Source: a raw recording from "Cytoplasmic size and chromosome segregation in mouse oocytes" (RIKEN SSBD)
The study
The authors artificially decrease or enlarge the cytoplasm of mouse oocytes, film these alongside controls, and examine the spindle, which has no centrosomes, and the chromosomes during meiosis I.

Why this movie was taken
It is one recording of many, collected to compare oocytes of different cytoplasmic size. Whether this oocyte is halved, doubled or a control was not recorded, nor was its stage at the first frame. Left panel: fluorescence, a maximum projection of 11 planes 4 µm apart; green (EGFP channel) is probably spindle microtubules and magenta (mCherry channel) probably chromosomes, both inferred because the archive names no markers. Right panel: transmitted light, middle plane only. The field is 53 µm wide, so a cell may not fit in it. There are 200 frames, about 4.87 min apart, from 0 to 968.7 min; 17 are missing and black. Jumps of the whole field are probably the microscope re-centring. Images are smoothed with one fixed contrast per channel; bleaching is uncorrected and weak signal may be mostly background. Nobody selected this recording for its content, so it may be uneventful.

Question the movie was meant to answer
How do the green and magenta signals and the cell outline change over time in this oocyte, if at all?

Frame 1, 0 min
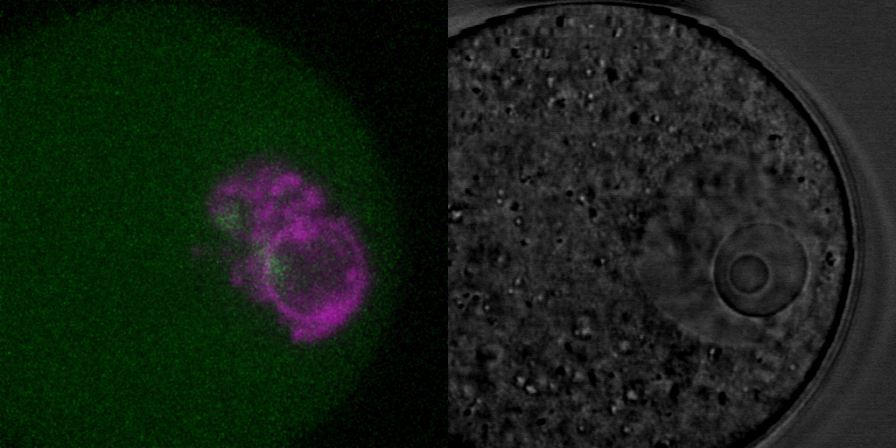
This mouse oocyte has not yet visibly resumed meiosis: its nucleus, the germinal vesicle, appears intact as a smooth, granule-free region lying off-centre near the cortex. One frame cannot tell prophase I arrest from the last minutes before nuclear breakdown. Inside sits one large round nucleolus, itself containing a vacuole. Chromatin, the probable mCherry label, rims that nucleolus and spreads in clumps through the rest of the nucleus, so the chromosomes have not yet condensed into separate bivalents. A rim like this is typical of fully grown oocytes competent to mature.

The probable microtubule reporter is mostly diffuse in the cytoplasm, with two weak patches at or over the nucleus. These may be acentriolar microtubule-organising centres, but the projection cannot place them in depth. There is no spindle.

In other work, CDK1 activation breaks down the nuclear envelope, microtubules gather around the chromosomes, and organising centres sort into two poles. The spindle then migrates to the cortex and the oocyte divides very unequally, expelling a small polar body. The study asks how cytoplasmic volume affects spindle building and chromosome segregation. The visible arc fits a cell about 55 µm across, against 70–80 µm for a normal mouse oocyte (PMC4728387), so roughly a third to a half of the usual volume; this may be a halved oocyte, but that is a guess.

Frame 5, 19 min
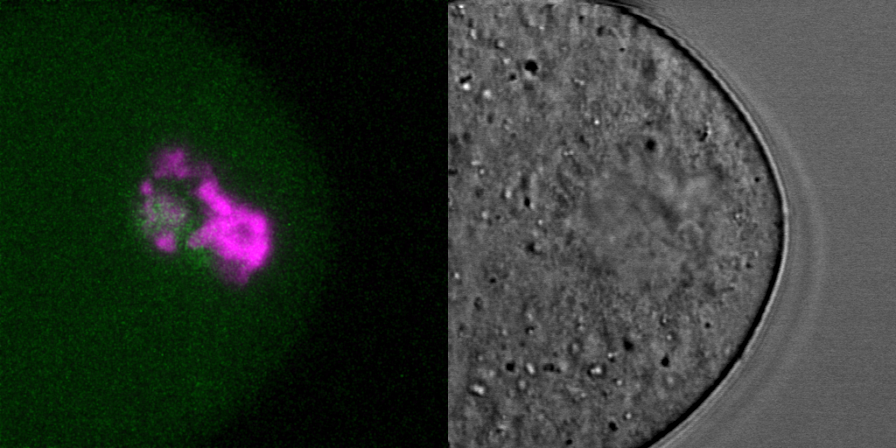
The oocyte has undergone germinal vesicle breakdown, the visible commitment to meiosis I. At 5 and 10 min the nucleus still has a sharp border and a large round nucleolus. By 15 min both are gone and a blurred, granule-poor zone remains, so the envelope opened and the nucleolus dispersed within about five minutes. A focus shift alone would not explain this, because the projected chromatin changes at the same step: its wide rim collapses into a compact, brighter mass with a small dark centre at 19 min, and a looser loop of clumps extends toward the cell interior. Compaction probably concentrates the label; individual bivalents are not resolved.

Such abruptness fits switch-like CDK1 activation, which phosphorylates lamins and nuclear pores and drives condensin.

The probable microtubule signal remains faint patches beside the chromatin and within the loop, perhaps organising centres now reaching the chromosomes. No spindle has formed.

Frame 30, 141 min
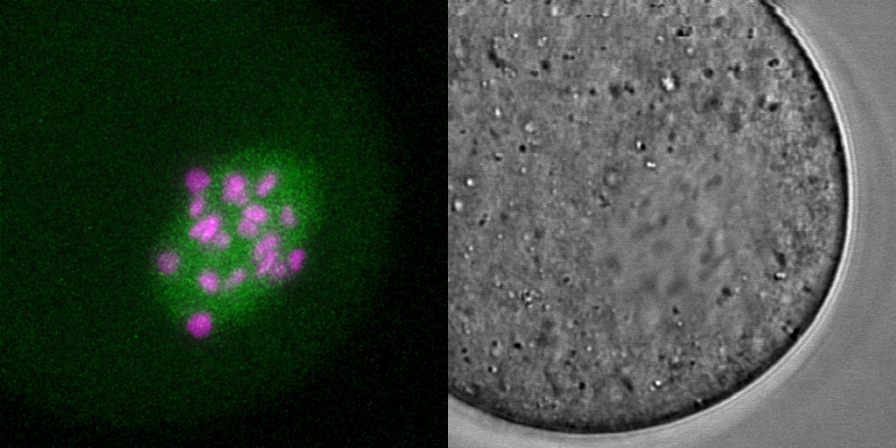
The oocyte has built its acentriolar spindle and individualised its chromosomes, but has not aligned them. By 58 min the chromatin mass has resolved into compact bodies, probably bivalents (overlap prevents a count of the expected 20), around a diffuse ball of probable microtubules. This ball strengthens to 83 min, when many chromosomes lie at its rim. In other mouse oocytes, chromatin-generated RanGTP promotes microtubule assembly, and chromosomes move outward over the microtubule ball.

From about 92 min the ball elongates, from roughly 18 by 16 µm at 83 min to 25 by 15 µm at 112 min and about 26 µm long at 122 min, easing back to about 24 µm as an oblique ellipse at 141 min. Kinesin-5 sliding of antiparallel microtubules, with organising centres sorting to the ends, probably drives this bipolarisation, but no focused poles are resolved. Chromosomes remain scattered along the spindle, one near its end, so this is prometaphase. In transmitted light the spindle region excludes granules. It remains off-centre, and the oocyte's outline stays round without a polar body.

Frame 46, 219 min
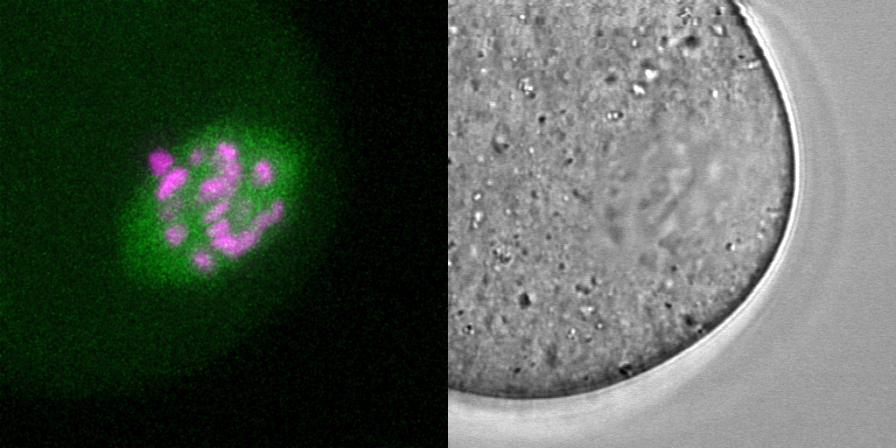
The oocyte is still in prometaphase, but its chromosomes are beginning to congress. At 141 and 156 min they lie across most of the spindle, with one close to an end. By 219 min most occupy a broad, uneven band across its middle, leaving caps of probable microtubules at both ends; their spread along the axis has fallen from about 19 to 14 µm. The oblique spindle meanwhile shortens in view from about 24 to 20 µm by 170 min and is back near 24 µm at 219 min, through real shortening or tilting out of the plane. Because it ends at its starting length, the chromosomes have rearranged within it rather than the spindle lengthening.

In other mouse oocytes, chromosomes first form an equatorial belt around the spindle, moved by motors and polar ejection forces, and kinetochore attachments are then slowly corrected. Several chromosome bodies now appear elongated roughly along the spindle axis, which could reflect tension on bivalents, but overlap in the projection could look similar. There is no tight metaphase plate.

From 195 min the cortex beside the spindle flattens on one flank and curves more sharply, and the spindle lies about 3 µm closer to it. This may be early migration or just cell deformation; there is no polar body.

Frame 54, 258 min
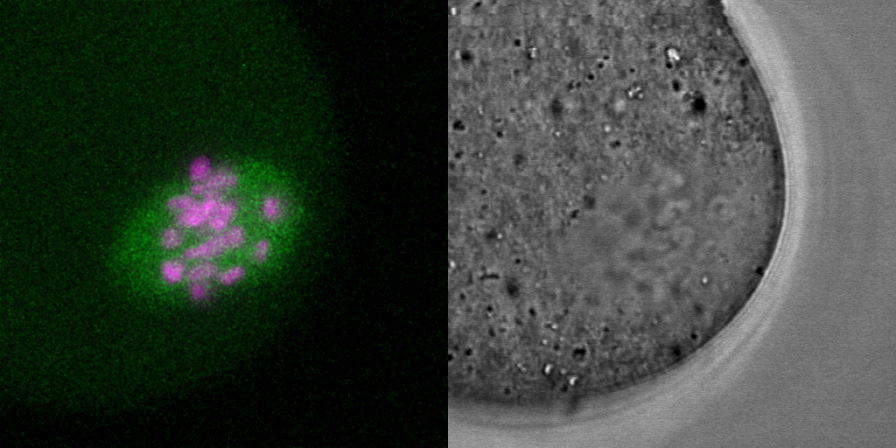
The oocyte continues a halting congression, but still has no complete metaphase plate. At 248 min most chromosomes occupy a more compact band across the spindle's middle, about 12 µm deep along the axis, but by 258 min the set is spread over about 15 µm again, as wide as at 219 min. One or two remain toward the cortex-facing end, the clearest of them throughout the interval. At 258 min several bodies, including a long bar near the centre, lie along the spindle axis, strengthening the idea that bivalents are under tension as kinetochores attach to opposite poles. One chromosome stays at the spindle's flank, at or just beyond the visible microtubules and near the equator; its attachment is unknown.

The spindle keeps its length of about 23–24 µm. It turns by roughly 25° to 239 min, bringing one end more directly toward the nearest cortex, then swings about 10° back by 258 min, so it is oblique rather than end-on. In other oocytes actin positions the spindle this way, though rolling of the cell could also turn it. The flattened flank and bulge persist without a polar body. Unfinished alignment may be keeping the spindle checkpoint active, but this movie does not report it.

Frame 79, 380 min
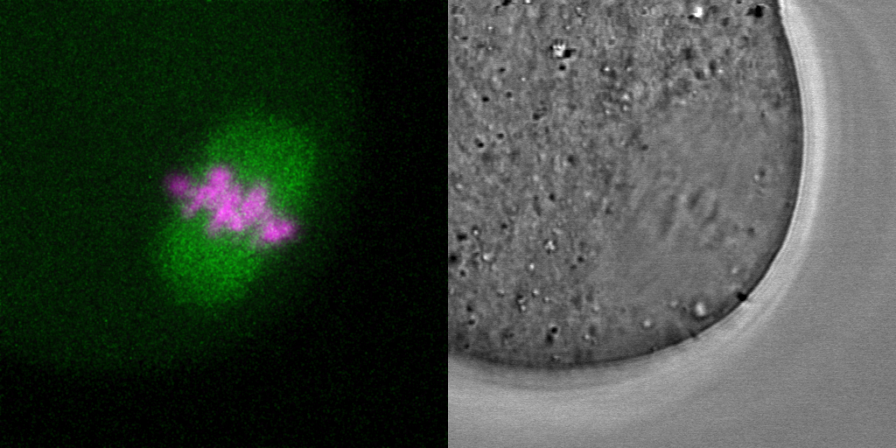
The oocyte has gathered its chromosomes into a narrow equatorial band, approaching or at metaphase I. The chromosome left near the cortex-facing end at 258 min is no longer isolated there by 277 min, so it probably congressed. The band does not tighten steadily: it is about 8 µm deep at 277 min, spreads to 11–12 µm at 307 and 326 min, through tilt or chromosome oscillation, and narrows to about 7 µm by 375–380 min, with clear caps of probable microtubules on either side. Bar-like bodies in transmitted light, roughly parallel to the spindle axis, fit bivalents pulled toward opposite poles. A probable flank chromosome stays in line with the plate but just outside the visible microtubules, so alignment does not prove stable attachment.

The spindle keeps its length of about 24 µm. It turns roughly 35° overall, about 14° of it by 268 min and most of the rest after 350 min, with wavering between. It lies roughly parallel to the nearest cortex from 268 min on, having lost the oblique approach of 258 min early. Actin forces or whole-cell rolling could do this. In other oocytes, end-on orientation favours a small polar body. Here, chromosome separation has not begun and no polar body is visible.

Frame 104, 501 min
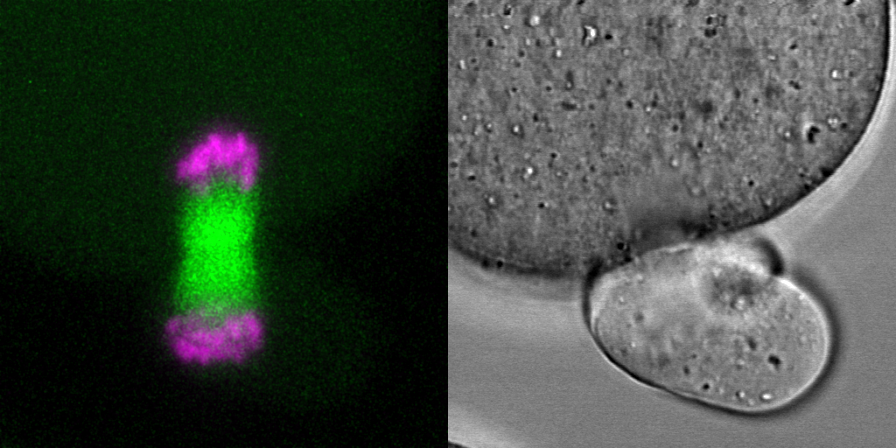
The oocyte has carried out anaphase I and is expelling a polar body, about eight hours after nuclear breakdown. Until about 477 min it stays in metaphase; the chromosome scatter at 394–409 min is reversed by 414 min, so probably reflects a tilted plate. At 482 min the chromosomes span about 10 µm along the spindle axis, at 487 min 13 µm, and by 492 min they form two sets about 11 µm apart, which reach 21 µm by 501 min. Probably APC/C freed separase to cleave arm cohesin, while falling CDK1 activity let microtubules bundle into the strong midzone between them. That bundle, still 8–9 µm wide, crosses the cell boundary, so cytokinesis is probably unfinished. No laggard is visible, although the flank chromosome persisted to 482 min.

Between 443 and 467 min the spindle turns about 70° while staying parallel to the nearest cortex, as whole-cell rolling would do. Between 487 and 501 min it swings nearly 90°, from parallel to perpendicular. The protrusion already bulges beside the still-oblique spindle at 492 min, and one chromosome set then enters it, so the spindle probably rotated relative to the cortex. In other oocytes, most spindles already lie perpendicular at anaphase I onset, and membrane protrusion accompanies anaphase (PMC6168559). The polar body, roughly 29 by 18 µm, is large, perhaps because the spindle was poorly oriented or the oocyte small.

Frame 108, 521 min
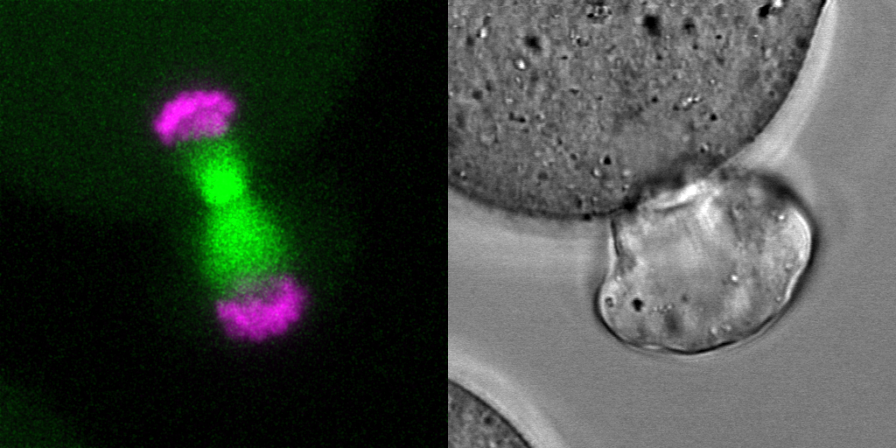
The oocyte is moving into telophase, with cytokinesis well advanced but not complete. The spindle midzone, 8–9 µm wide and nearly parallel-sided at 501 min, has a waist by 506 min that narrows to roughly 5 µm by 521 min. An actomyosin ring is probably squeezing the microtubules where polar body meets oocyte. A thin, dimmer line crosses the waist, with the brightest microtubules just on the oocyte side; in other cells, dense crosslinker proteins at a forming midbody can exclude label this way.

Chromosome separation grows from about 21 to 25 µm by 511–516 min, then stops and is about 24 µm at 521 min, so anaphase elongation is largely over. Both sets have compacted into arcs convex toward the poles, with no laggard visible, although a missegregated whole chromosome could be hidden within either.

The polar body remains large, about 25 by 21 µm, and its outline buckles and bulges repeatedly, probably from cortical contraction. The spindle tilts about 20°, mostly by 511 min.

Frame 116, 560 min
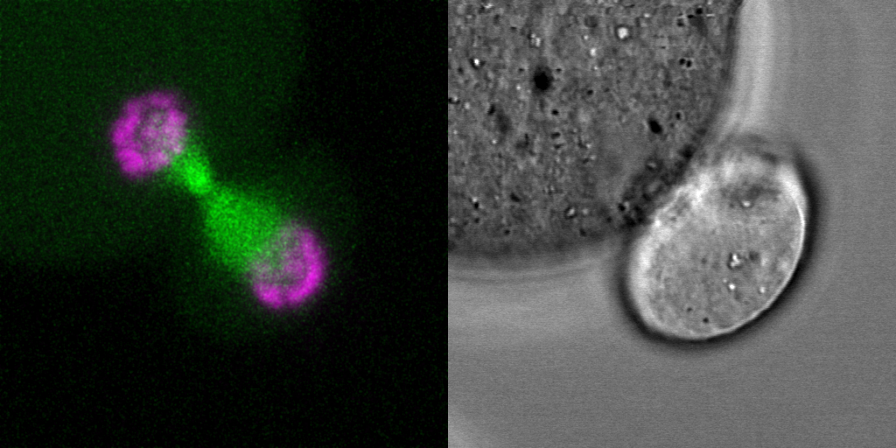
The oocyte is nearing the end of polar body cytokinesis, while its chromosome sets are reorganising. The midzone waist tightens from about 5 µm to roughly 3 µm, yet microtubules still run through it, so abscission is not shown. Probable microtubules stay brightest just on the oocyte side of the waist, while the fan in the polar body dims, perhaps from depolymerisation.

Elongation has ended: chromosome separation slips from 24 to about 23 µm. The chromosome arcs open from about 545 min, becoming a nearly closed ring in the oocyte and a cup in the polar body by 560 min, with faint microtubule signal inside each. Other mouse oocytes enter meiosis II without rebuilding a nucleus (PMC4418673), so chromosomes may be spreading over new microtubules, but tilting sets could look similar.

The polar body stops buckling and becomes a smooth oval, about 25 by 18 µm, consistent with relaxing cortical contractility. The spindle turns about 25–30° together with the polar body, so whole-cell rolling best explains this rotation.

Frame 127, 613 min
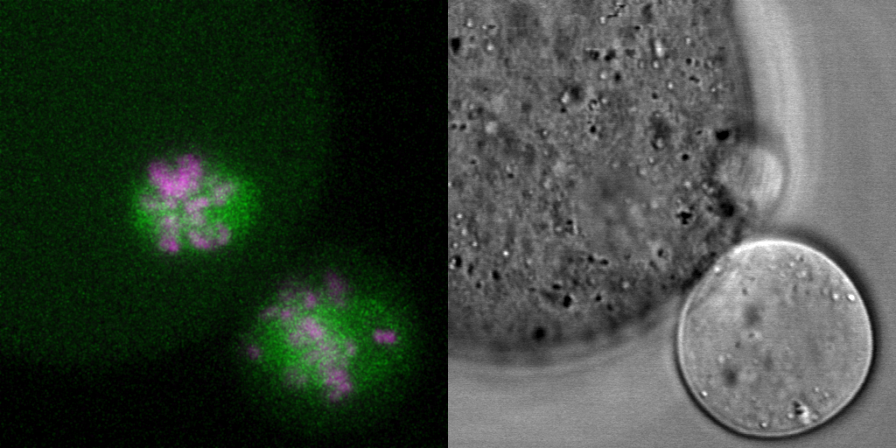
The oocyte has dismantled its meiosis I midzone and entered a meiosis II prometaphase-like state. By 570 min the microtubule bridge has shrunk to a pointed remnant, and by 579 min it is gone, so the two cells no longer visibly share microtubules; membrane abscission remains unproven.

In the oocyte, the chromosome ring breaks into separate bodies, probably dyads, around a growing microtubule ball by 579 min. This supports the earlier guess of chromosomes spreading over new microtubules. By 613 min they lie across a spindle about 15 µm wide, unaligned. Rising CDK1 activity probably drives this without intervening nuclear formation.

The polar body follows about 15–25 minutes later. Its chromatin looks diffuse at 584 min, through partial decondensation or tilt, then resolves into bodies by 594–604 min. At 613 min a loose chromosome band crosses its microtubules, with an outlier toward each end. Its large cytoplasmic share, now rounded to 23 µm, may support this spindle. A 7-µm body beside it shows no chromosomes, so is probably a cytoplasmic fragment.

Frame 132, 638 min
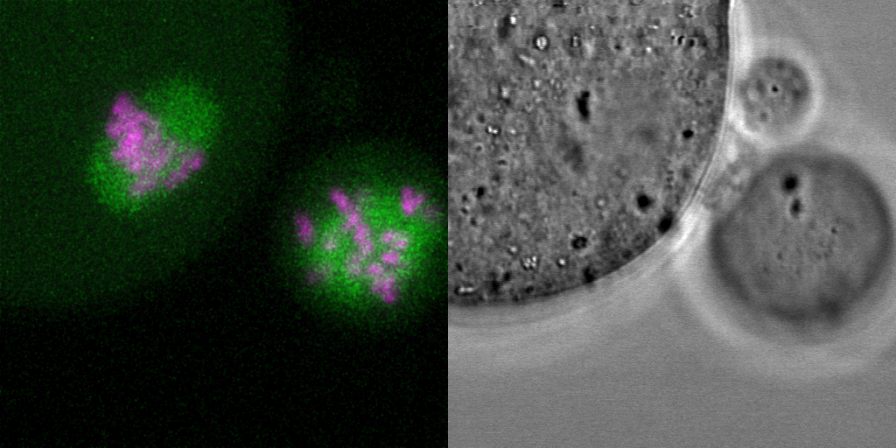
The oocyte has built a bipolar meiosis II spindle and is gathering its chromosomes, probably dyads, at the middle. The rounded microtubule mass at 613 min lengthens to about 17–19 µm by 638 min, with probable microtubule caps on both sides of an uneven chromosome band. Bipolarity took about an hour from the microtubule ball at 579 min, much the same as the interval between ball and ellipse in meiosis I; what meiosis II saves is the delay between nuclear breakdown and the ball. The spindle lies roughly parallel to the nearest cortex, as is common in mouse meiosis II. The band is too loose to call metaphase.

The polar body has not kept pace. Its chromosomes lie around the microtubules at 623–628 min, then form an irregular row with several outliers, so the band seen at 613 min was not a stable plate. Rolling probably contributes to this rearrangement, but weak kinetochore attachment or pole organisation is also possible.

The small neighbouring body still shows no chromosomes, supporting a cytoplasmic fragment.

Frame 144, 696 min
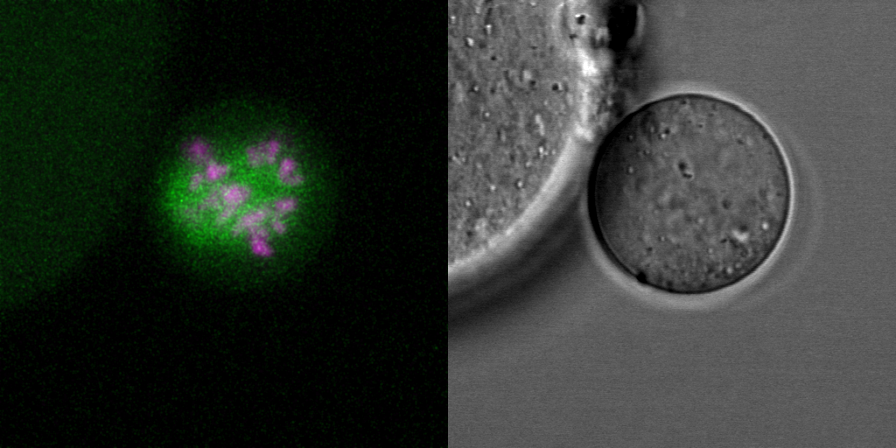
The polar body has built its own bipolar, meiosis II-like spindle, so the earlier idea of failed pole organisation is weakened. By 657 min its microtubules form an ellipse that nearly spans the cell, and by 662 min most chromosomes form a narrow plate, tighter than the oocyte's. Small groups nevertheless sit at both ends, 21–23 µm apart. Outliers already lay there at 647 min and the plate persists, so these are probably uncongressed chromosomes rather than an anaphase. Attachment to one pole only, or weak plus-end-directed transport, could strand them. Such stranding is reversible: between 672 and 682 min one end group moves inward by about 5 µm while the spindle keeps its 21-µm length, so it probably began to congress.

From 682 min the spindle swings and shortens in view, and by 696 min chromosomes scatter across a rounder microtubule mass about 17 µm long. Rolling that tilts the spindle could produce part of this in projection; loss of alignment is also possible.

The oocyte's meiosis II spindle swings about 40° by 657 min and most of the way back by 667 min, so this is rocking rather than a lasting reorientation. Its chromosomes remain a loose equatorial band; the spindle is partly cut off from about 677 min and out of view at 696 min.

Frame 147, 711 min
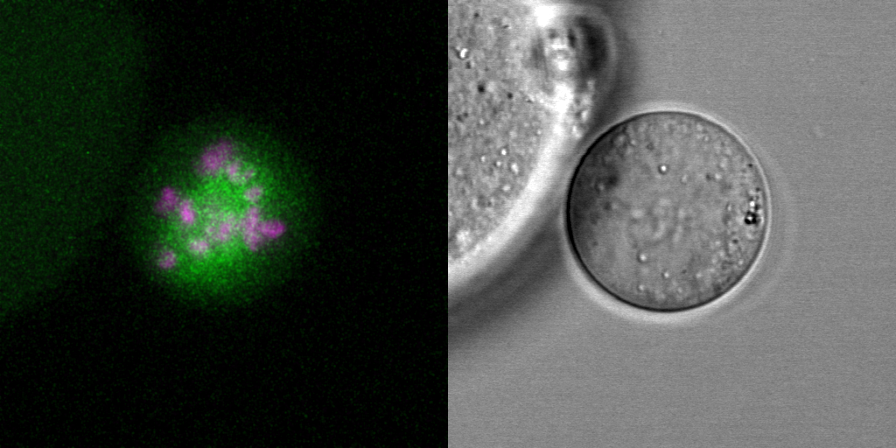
The polar body remains in a prometaphase-like state, with its chromosomes, probably dyads, still spread over the microtubule mass and no return of the 667-min plate. Between 696 and 711 min they shift into several clumps around the microtubules, with smaller bodies between them, across roughly 15 µm. Probable microtubules are strongest centrally and on one side, without two clear polar caps. They do not form two separating sets, and the cell stays a smooth sphere about 24 µm across without a furrow, so there is no sign of anaphase.

Granules gather near the side facing away from the oocyte by 706 min, which fits the polar body rolling. The microtubule mass still measures about 17 by 11–13 µm, so an intact 21-µm spindle would be tilted by some 35–40° rather than seen end-on. Tilt of that size could broaden a plate to about 8 µm, which explains part of the scatter but probably not all of it; unstable kinetochore attachment remains possible.

The oocyte shows only diffuse label here, because its meiosis II spindle is still out of view. The small granular neighbouring body, about 9–10 µm when sharply focused at 706 min, again shows no chromosomes, supporting a cytoplasmic fragment.

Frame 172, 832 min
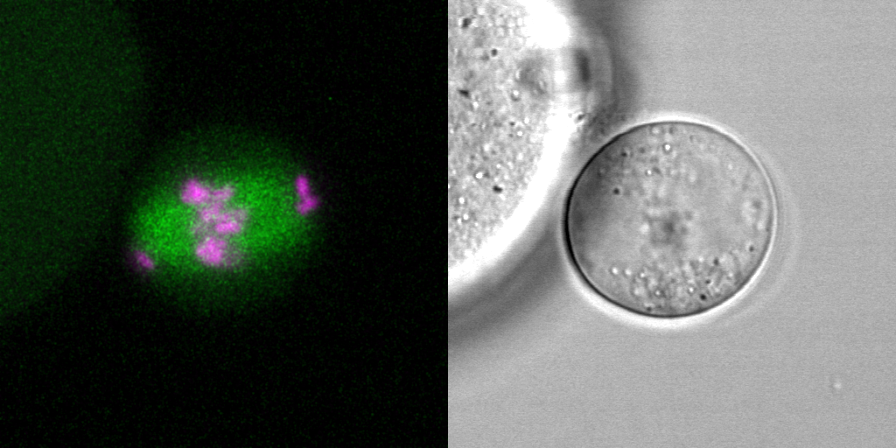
The polar body again shows an organised, bipolar meiosis II-like spindle, but its chromosomes move between plate and poles rather than staying put. By 745 min an equatorial band lies between two probable microtubule caps, and by 813 min it is a narrow plate on a spindle of about 20 µm, nearly spanning the cell, with granules excluded to its flanks. The spindle was therefore not lost during the scatter at 696–711 min, though its chromosomes may really have been unaligned.

From 745 to 779 min several chromosomes lie at the oocyte-facing end, the other end is bare, and the plate sits about 2 µm off-centre toward that bare end. By 793 min only one is clear at the oocyte-facing end, so most probably congressed. From 798 min a pair appears in the other half, about 6 µm from the spindle centre, and by 823 min it has reached that end, 10 µm out, while the spindle keeps its length. A changing tilt could add to this, but the pair probably lost attachment to one pole and was drawn to the other. Groups then sit at both ends, about 20–21 µm apart; the intact plate argues against anaphase.

The spindle axis rocks by 40° or more each way as granules shift, consistent with continued rolling. At 832 min the plate looks looser, which tilt could explain. The oocyte's own spindle remains out of view.

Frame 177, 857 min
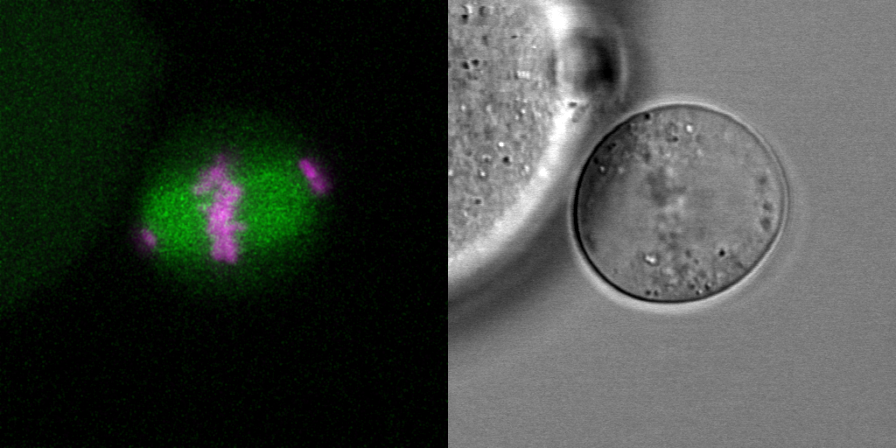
The polar body holds a meiosis II-like metaphase plate, with its polar chromosomes still not congressed. The looser plate at 832 min becomes a narrow band about 4 µm wide and 12–13 µm long by 857 min, between two clear caps of probable microtubules. Because the band narrows as the cell turns, the earlier looseness was probably mostly tilt, although some chromosomes could have settled closer to the equator.

The spindle swings about 35–40° by 837 min and returns by 842 min. The granules move with it, which supports rocking of the whole cell rather than spindle rotation inside it. The end groups follow this swing and stay about 21 µm apart, but since the cell turns as a unit, this cannot separate one-pole attachment from trapping at the cortex.

No furrow or plate splitting appears. In the oocyte, Emi2 normally inhibits APC/C and maintains metaphase II arrest; this large polar body may have inherited enough of that activity to stall, but this is a guess.

